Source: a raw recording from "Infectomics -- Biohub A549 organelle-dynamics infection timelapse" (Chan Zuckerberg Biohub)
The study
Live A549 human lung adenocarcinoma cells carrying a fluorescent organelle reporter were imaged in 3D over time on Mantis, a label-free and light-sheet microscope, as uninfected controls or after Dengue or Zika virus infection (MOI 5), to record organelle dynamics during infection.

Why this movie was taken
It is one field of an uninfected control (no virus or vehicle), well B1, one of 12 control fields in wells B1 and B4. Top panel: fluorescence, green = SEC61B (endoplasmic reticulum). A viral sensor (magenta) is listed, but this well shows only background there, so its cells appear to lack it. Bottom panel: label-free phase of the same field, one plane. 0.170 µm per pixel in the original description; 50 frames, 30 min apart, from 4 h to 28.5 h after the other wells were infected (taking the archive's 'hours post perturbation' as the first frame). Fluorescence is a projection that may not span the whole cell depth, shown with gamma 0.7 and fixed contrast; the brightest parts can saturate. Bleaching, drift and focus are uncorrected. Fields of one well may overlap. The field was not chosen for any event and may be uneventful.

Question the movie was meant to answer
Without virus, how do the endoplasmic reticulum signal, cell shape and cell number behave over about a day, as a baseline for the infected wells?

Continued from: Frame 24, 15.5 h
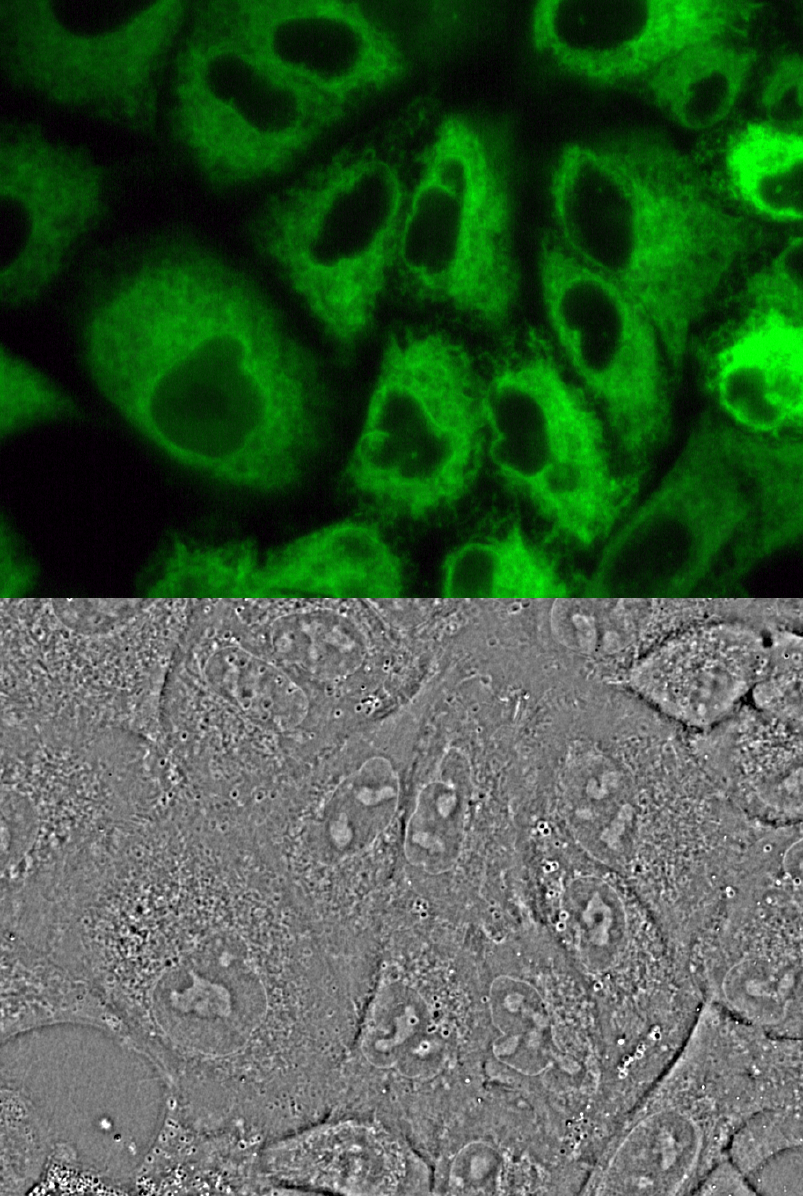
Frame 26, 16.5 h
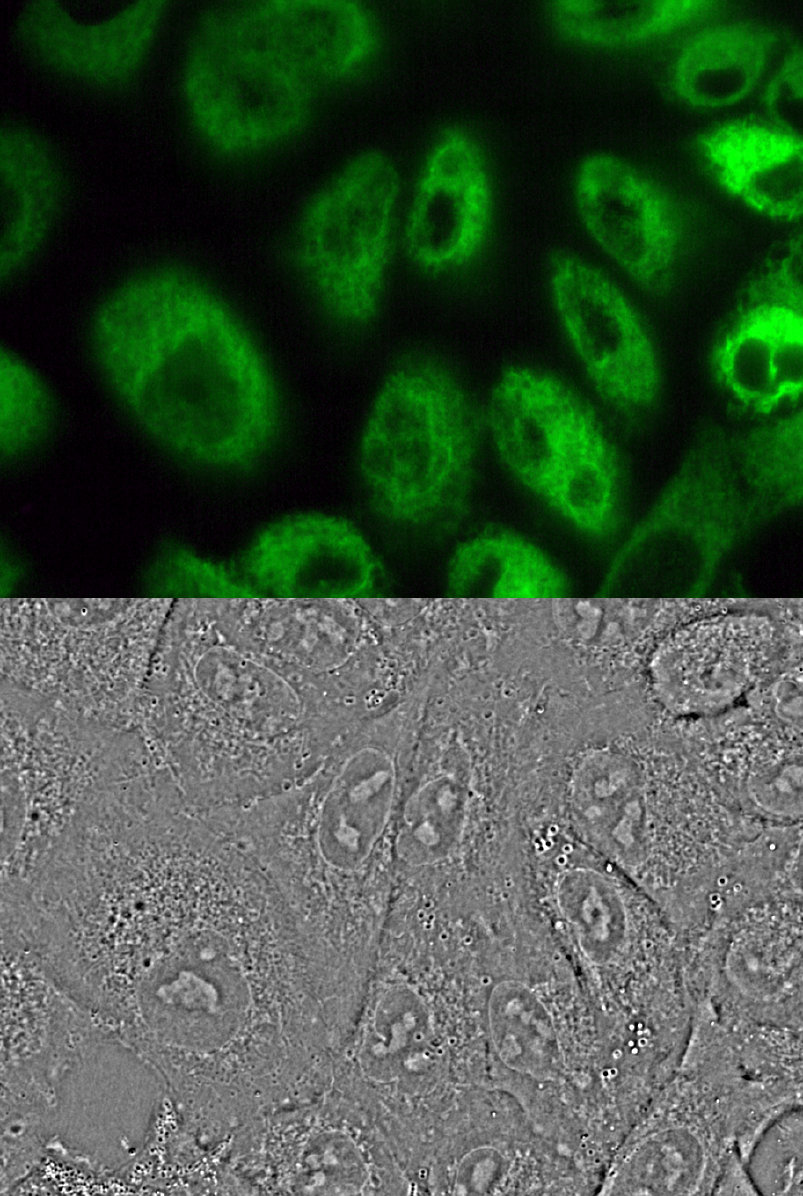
The cells stay in interphase: none rounds up or divides, so the count holds at five divisions. The visible bottom daughter completes its flattening as its sharp phase margin fades, whereas the upper-right daughter remains compact and becomes more oval over two hours after division. Sister pairs thus respread at different rates, probably through differences in adhesion or crowding. At the left edge, neighbours keep advancing into the open substrate, and the gap shrinks markedly.

The abrupt loss of peripheral ER at 16.5 h is not collapse: phase shows the cells still spread, and SEC61B now lies across several nuclei, as expected if fluorescence sampled higher, near the upper nuclear envelope. Other control fields of the well dim at the same time, which supports this. This level reveals folds over the left lower nucleus and a SEC61B-lined partition in a bright right-edge cell, probably a deep envelope fold or lobes.

The right lower daughter's extra compartment appears clearly separate at 16.0 and 16.5 h; a lobe joined at another height, a micronucleus or a vacuole remains possible.

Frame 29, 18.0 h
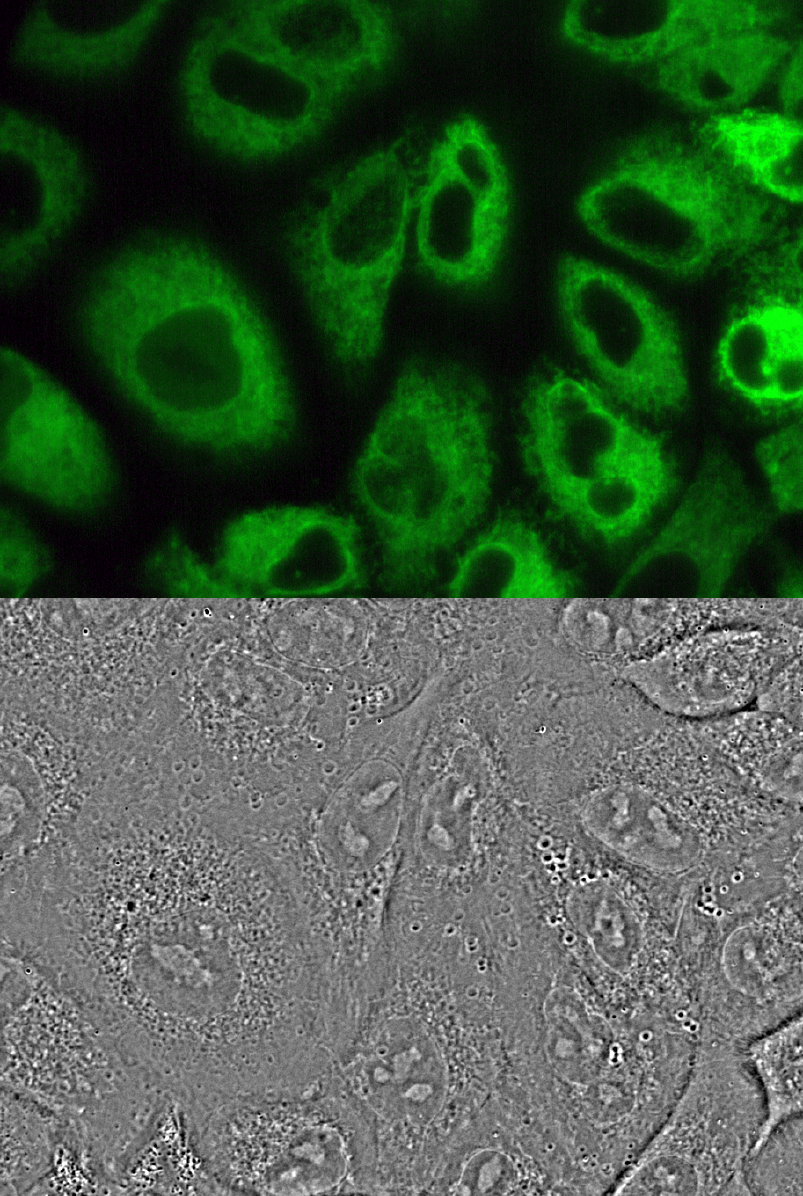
Most cells remain in interphase, and no division is seen, while migration and spreading close the remaining gap. Neighbours at the left edge have covered its open substrate by 18.0 h, and the same SEC61B-labelled neighbour moves further into the field, probably by lamellipodial crawling. The late-spreading upper-right daughter finally elongates into a tapered shape, about four hours after division. At the lower right edge, a dim cell that was still flat at 17.5 h draws in its margin by 18.0 h and leaves probable retraction fibres; mitotic rounding and simple retraction are both possible.

The ER apparently dims at 17.0 h, then peripheral ER and sharp nuclear rims return as fluorescence samples lower, again without matching phase changes. Across these levels, the partition in the bright right-edge nucleus goes from complete to ending short in a knob, favouring a deep envelope fold over two nuclei. The right central daughter still shows a small SEC61B-bounded compartment beside its main nucleus, as at 15.5 h, probably a lobe. The right lower daughter's extra compartment contains nucleolus-like material and nearly touches an indented main nucleus, again disfavouring a vacuole, but connection remains unproven.

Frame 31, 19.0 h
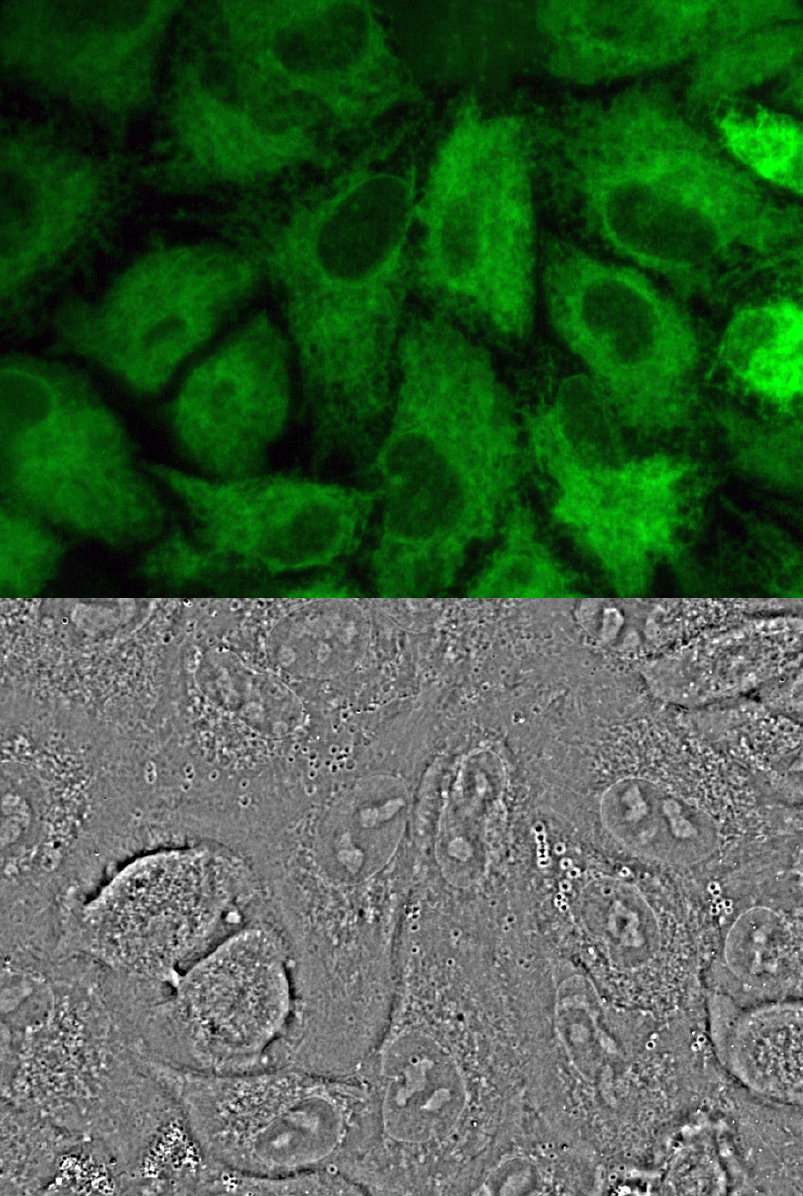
The large cell left of the central pair completes the sixth division, adding one cell. It still has an intact nucleus with a large nucleolus at 18.0 h. By 18.5 h its margin has drawn in sharply and SEC61B fills the former nuclear region, consistent with envelope breakdown. By 19.0 h, a cleft separates two daughters, so the visible progression takes under an hour. The parent remains broad and polygonal at 18.5 h, perhaps incompletely rounded. Each daughter contains a small SEC61B-poor area, probably chromatin or a reforming nucleus.

The peripheral ER seems to expand in the interphase cells, but phase shows no matching spreading; fluorescence probably samples nearer the substrate, exposing tubules that were already there. In the right central daughter, the two nuclear compartments look joined at 18.5 h, supporting a lobed nucleus. Dense ER hides the right lower daughter's extra compartment.

Two cells at the lower right edge probably pass through mitosis as well. The cell that drew in at 18.0 h is compact and sharply bounded at 18.5 h. Its dim neighbour loses the phase outline of its nucleus by 18.5 h, and at 19.0 h a heavily blebbing body lies there. No cleavage is visible inside the field, so neither is counted.

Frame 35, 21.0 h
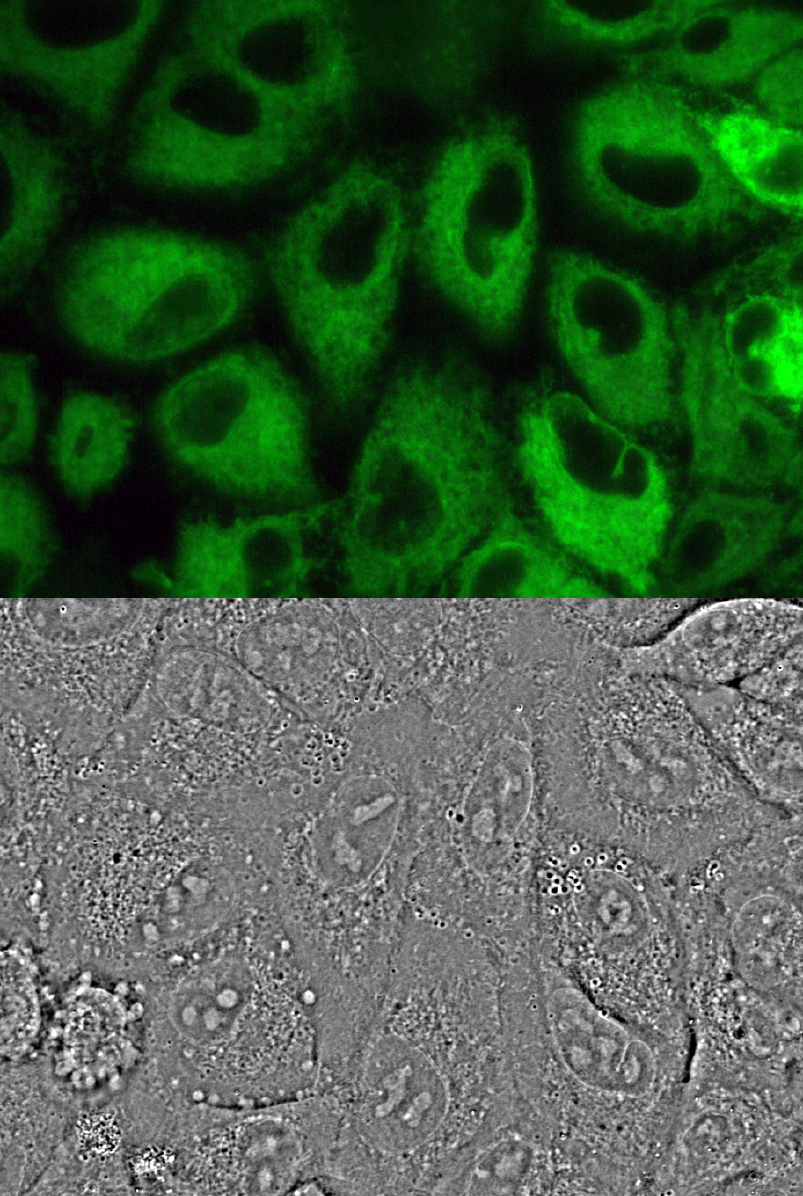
A seventh division begins and finishes as the sixth pair settles into G1. The cell at the lower left edge is spread at 20.0 h, a sphere at 20.5 h and two compact bodies by 21.0 h, one partly outside the field. Their margins bleb heavily, but the visible one has SEC61B around a small dark centre, favouring mitotic exit with nuclear reassembly over apoptosis. The sixth pair also blebs at 19.5 h, then flattens; SEC61B rims both nuclei by 20.0 h, and nucleoli enlarge afterwards.

The right lower daughter's two compartments become visibly continuous: by 21.0 h the SEC61B partition stops short in a knob, and phase shows one folded nucleus. My micronucleus alternative is now unlikely, though later fusion is not excluded.

The two compact lower-right cells respread, and SEC61B shows a nucleus in both by 20.0 h, as expected after mitosis; whether they are sisters or daughters of separate divisions cannot be told. Nuclei darken and tubules vanish elsewhere without phase changes, so fluorescence probably samples higher again.

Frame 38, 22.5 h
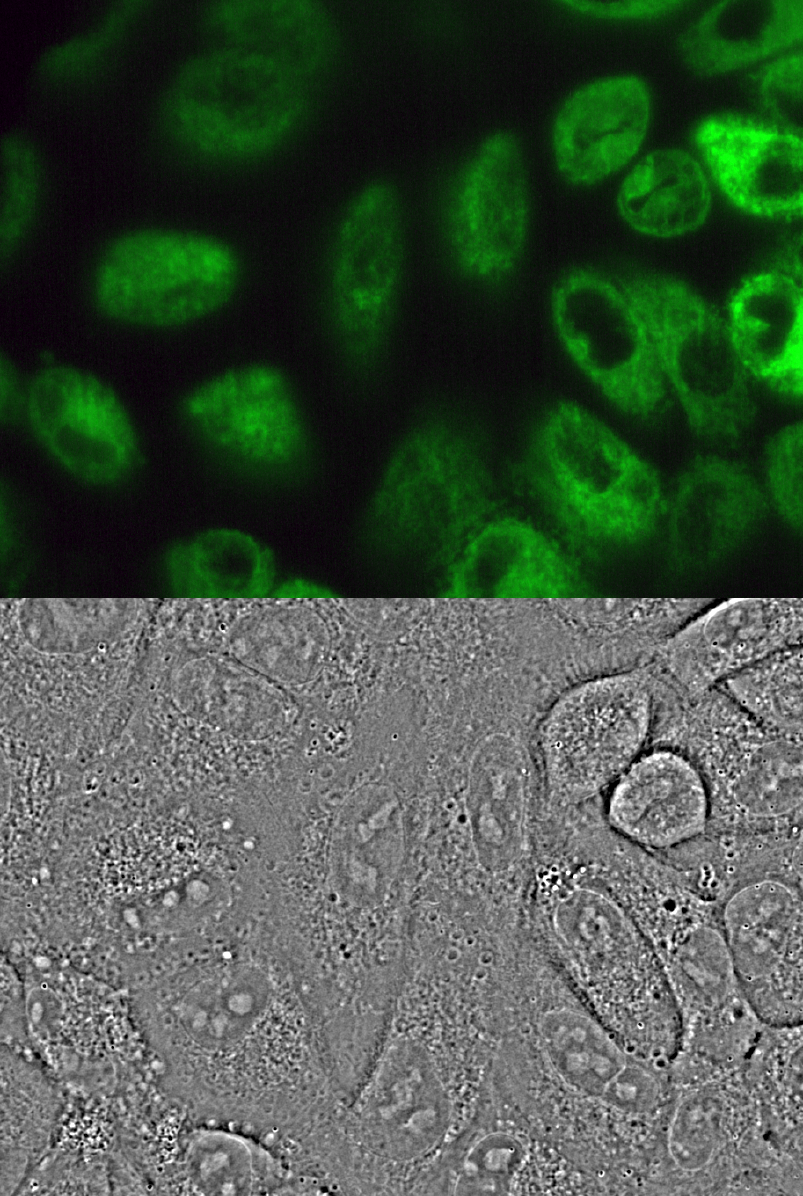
An eighth division adds one cell. The spread cell to the right of the central pair still has an intact nucleus and nucleoli at 21.5 h. By 22.0 h its margin has drawn in, leaving probable retraction fibres, and perforated SEC61B membrane fills the former nuclear area, consistent with envelope breakdown. Two compact daughters follow by 22.5 h. Like the sixth parent, it looks broad rather than spherical at 22.0 h. Narrow SEC61B-poor bars in both daughters are probably condensed chromatin; layered ER surrounds the bar in the rounder one. This is the same cell whose nucleus contracted at 9.5 to 10.0 h, so that episode did not prevent division half a day later.

The visible seventh-division daughter flattens as SEC61B rims its nucleus and its blebs diminish.

The right lower daughter's partition now appears complete in SEC61B, and phase also shows two adjoining compartments. A fold varying with height or a deepening constriction could explain this, so my 21.0 h evidence for continuity is less secure. Widespread loss of peripheral ER again lacks matching retraction in phase.

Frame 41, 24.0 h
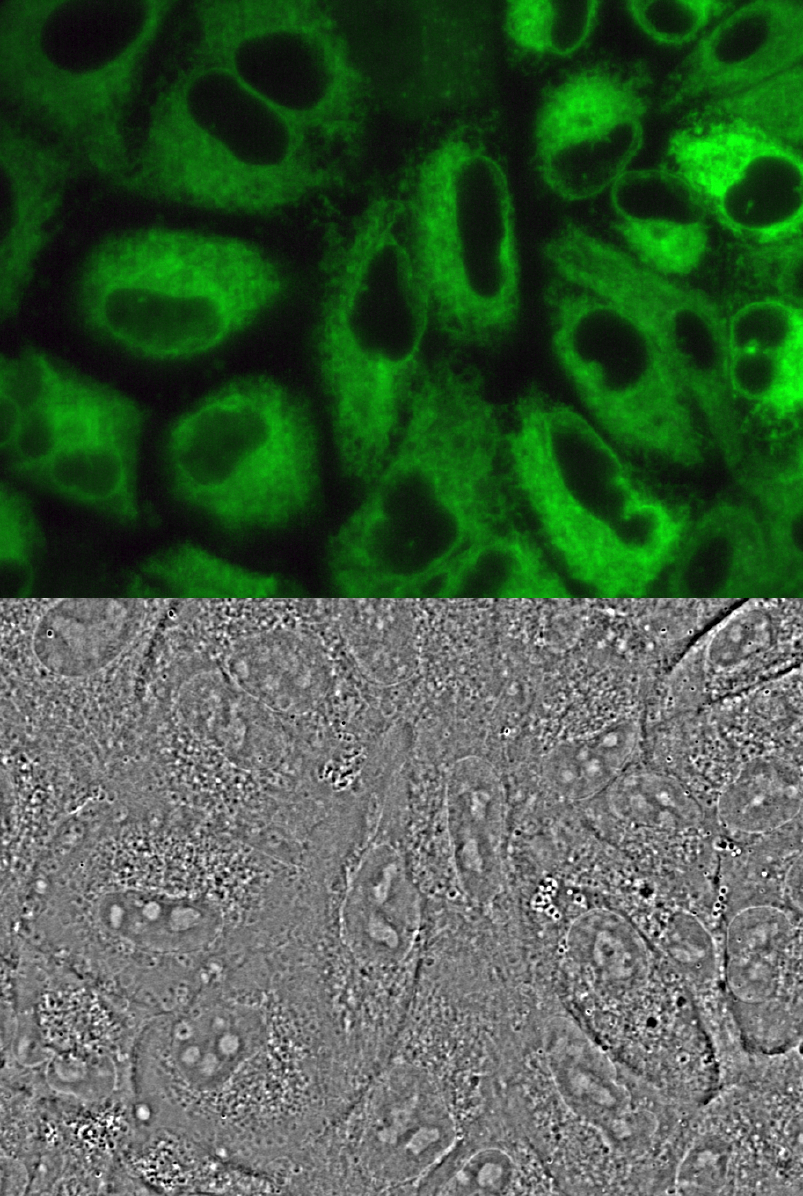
The eighth-division daughters rebuild their nuclei and rejoin the sheet quickly. By 23.0 h, SEC61B rims a small, irregular nucleus in each, and their sharp phase margins are fading. By 24.0 h the nuclei are larger, smoother ovals with distinct nucleoli, consistent with nuclear import and ribosomal RNA synthesis resuming. Most ER still lies away from the sister, as in earlier pairs.

A probable ninth division occurs at the upper edge: a rounded cell at 23.0 h becomes two compact bodies by 23.5 h, then flattened cells with SEC61B-rimmed nuclei by 24.0 h. Both extend outside the field, so the count is less certain. The visible seventh-division daughter spreads into a polygon, its blebs gone.

In the right lower daughter, the complete partition of 23.0 h opens into a knob-edged fold, and phase again suggests one indented nucleus. This favours a height-dependent fold over a deepening constriction. Peripheral ER returns without comparable spreading of interphase cells, again suggesting lower sampling.

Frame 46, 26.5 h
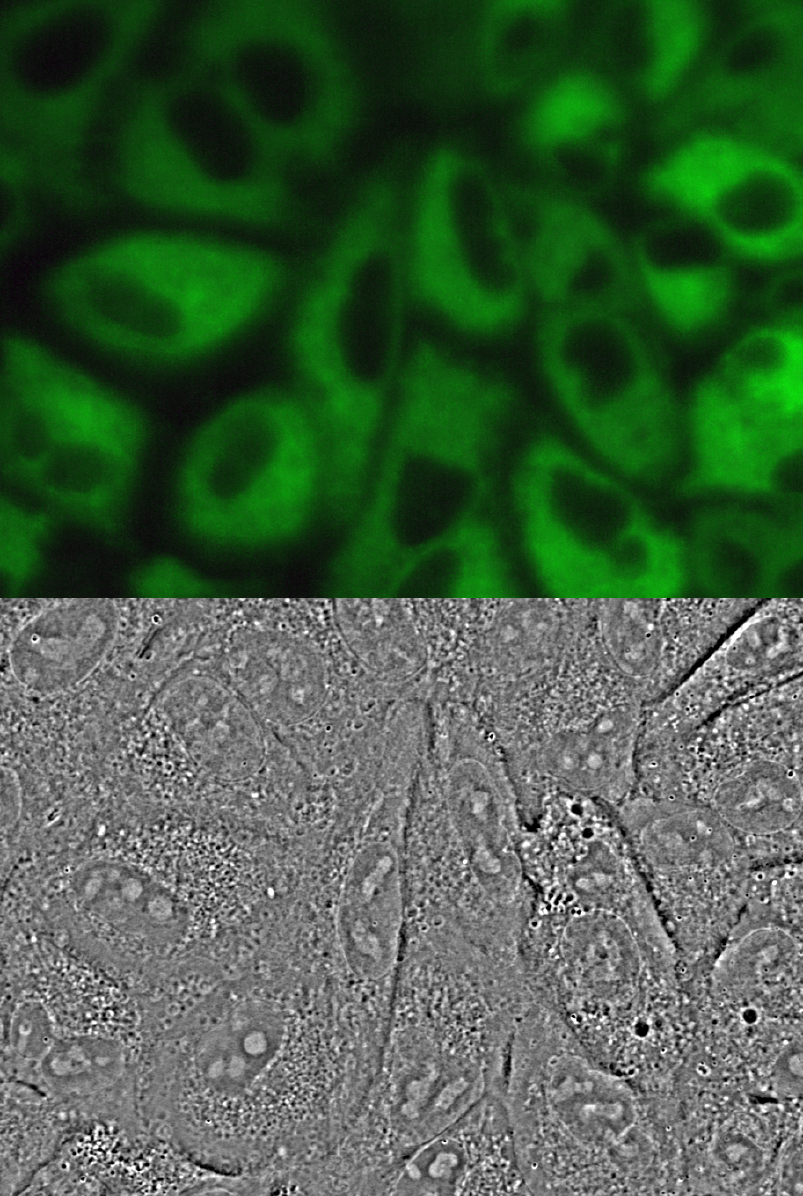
The cells complete no further division; recent daughters progress through G1 while neighbours rearrange by crawling. The clearest change is the slender cell below the eighth-division pair: over about two hours it draws its ER and small nucleus toward the right central daughter, becoming broader there as its far end thins. Phase confirms the nuclear shift, so this is probably migration with actomyosin-driven rear contraction rather than mitosis; its nucleus and nucleoli persist.

The eighth-division sisters move apart, yet both keep most ER on the side away from each other, so division polarity lasts about four hours. Both probable ninth-division daughters now show nuclei with nucleoli within the field. The left central daughter's nucleus narrows and lengthens, perhaps from lateral squeezing.

The right lower daughter's partition looks closed again at 25.5 h, so fold versus constriction remains unsettled. At 26.5 h SEC61B blurs everywhere while phase keeps crisp nucleoli, indicating fluorescence defocus, not ER breakdown.

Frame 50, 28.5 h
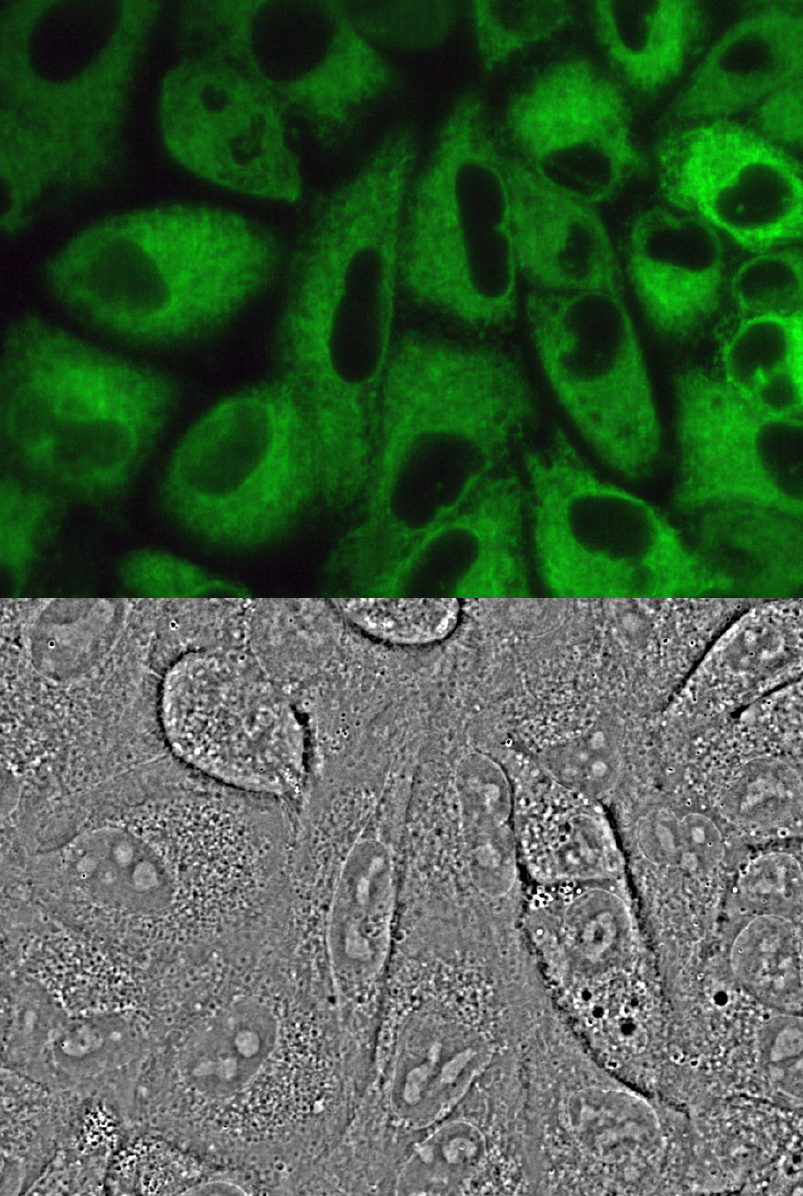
A tenth division probably begins as the movie ends. The upper-left cell keeps an intact nucleus at 28.0 h; by 28.5 h its margin has drawn in sharply and SEC61B fills the former nuclear area except for two small irregular patches. This fits envelope breakdown with ER excluded from chromatin or spindle, although no cleavage is seen. It is the left daughter of the upper-left pair, born between 5.5 and 6.0 h with a pinched nucleus, so its cycle lasted about 22 to 23 h, close to reported A549 doubling times of 22 to 24 h (PMC1368995, PMC7781920). A second rounded cell appears at the top edge, but only part is visible, so mitosis is uncertain there.

Elsewhere the cells stay in interphase. The eighth-division sisters still hold most ER on opposite far sides, extending that polarity to about six hours. Both central daughters' nuclei are now elongated; the right one gains a clear waist, in phase as well as SEC61B, and the left one only a shallow notch. Sharp ER from 27.0 h confirms the earlier blur was defocus.

As a baseline, virus-free cells proliferate without clear death, and their ER reorganises mainly around mitosis.

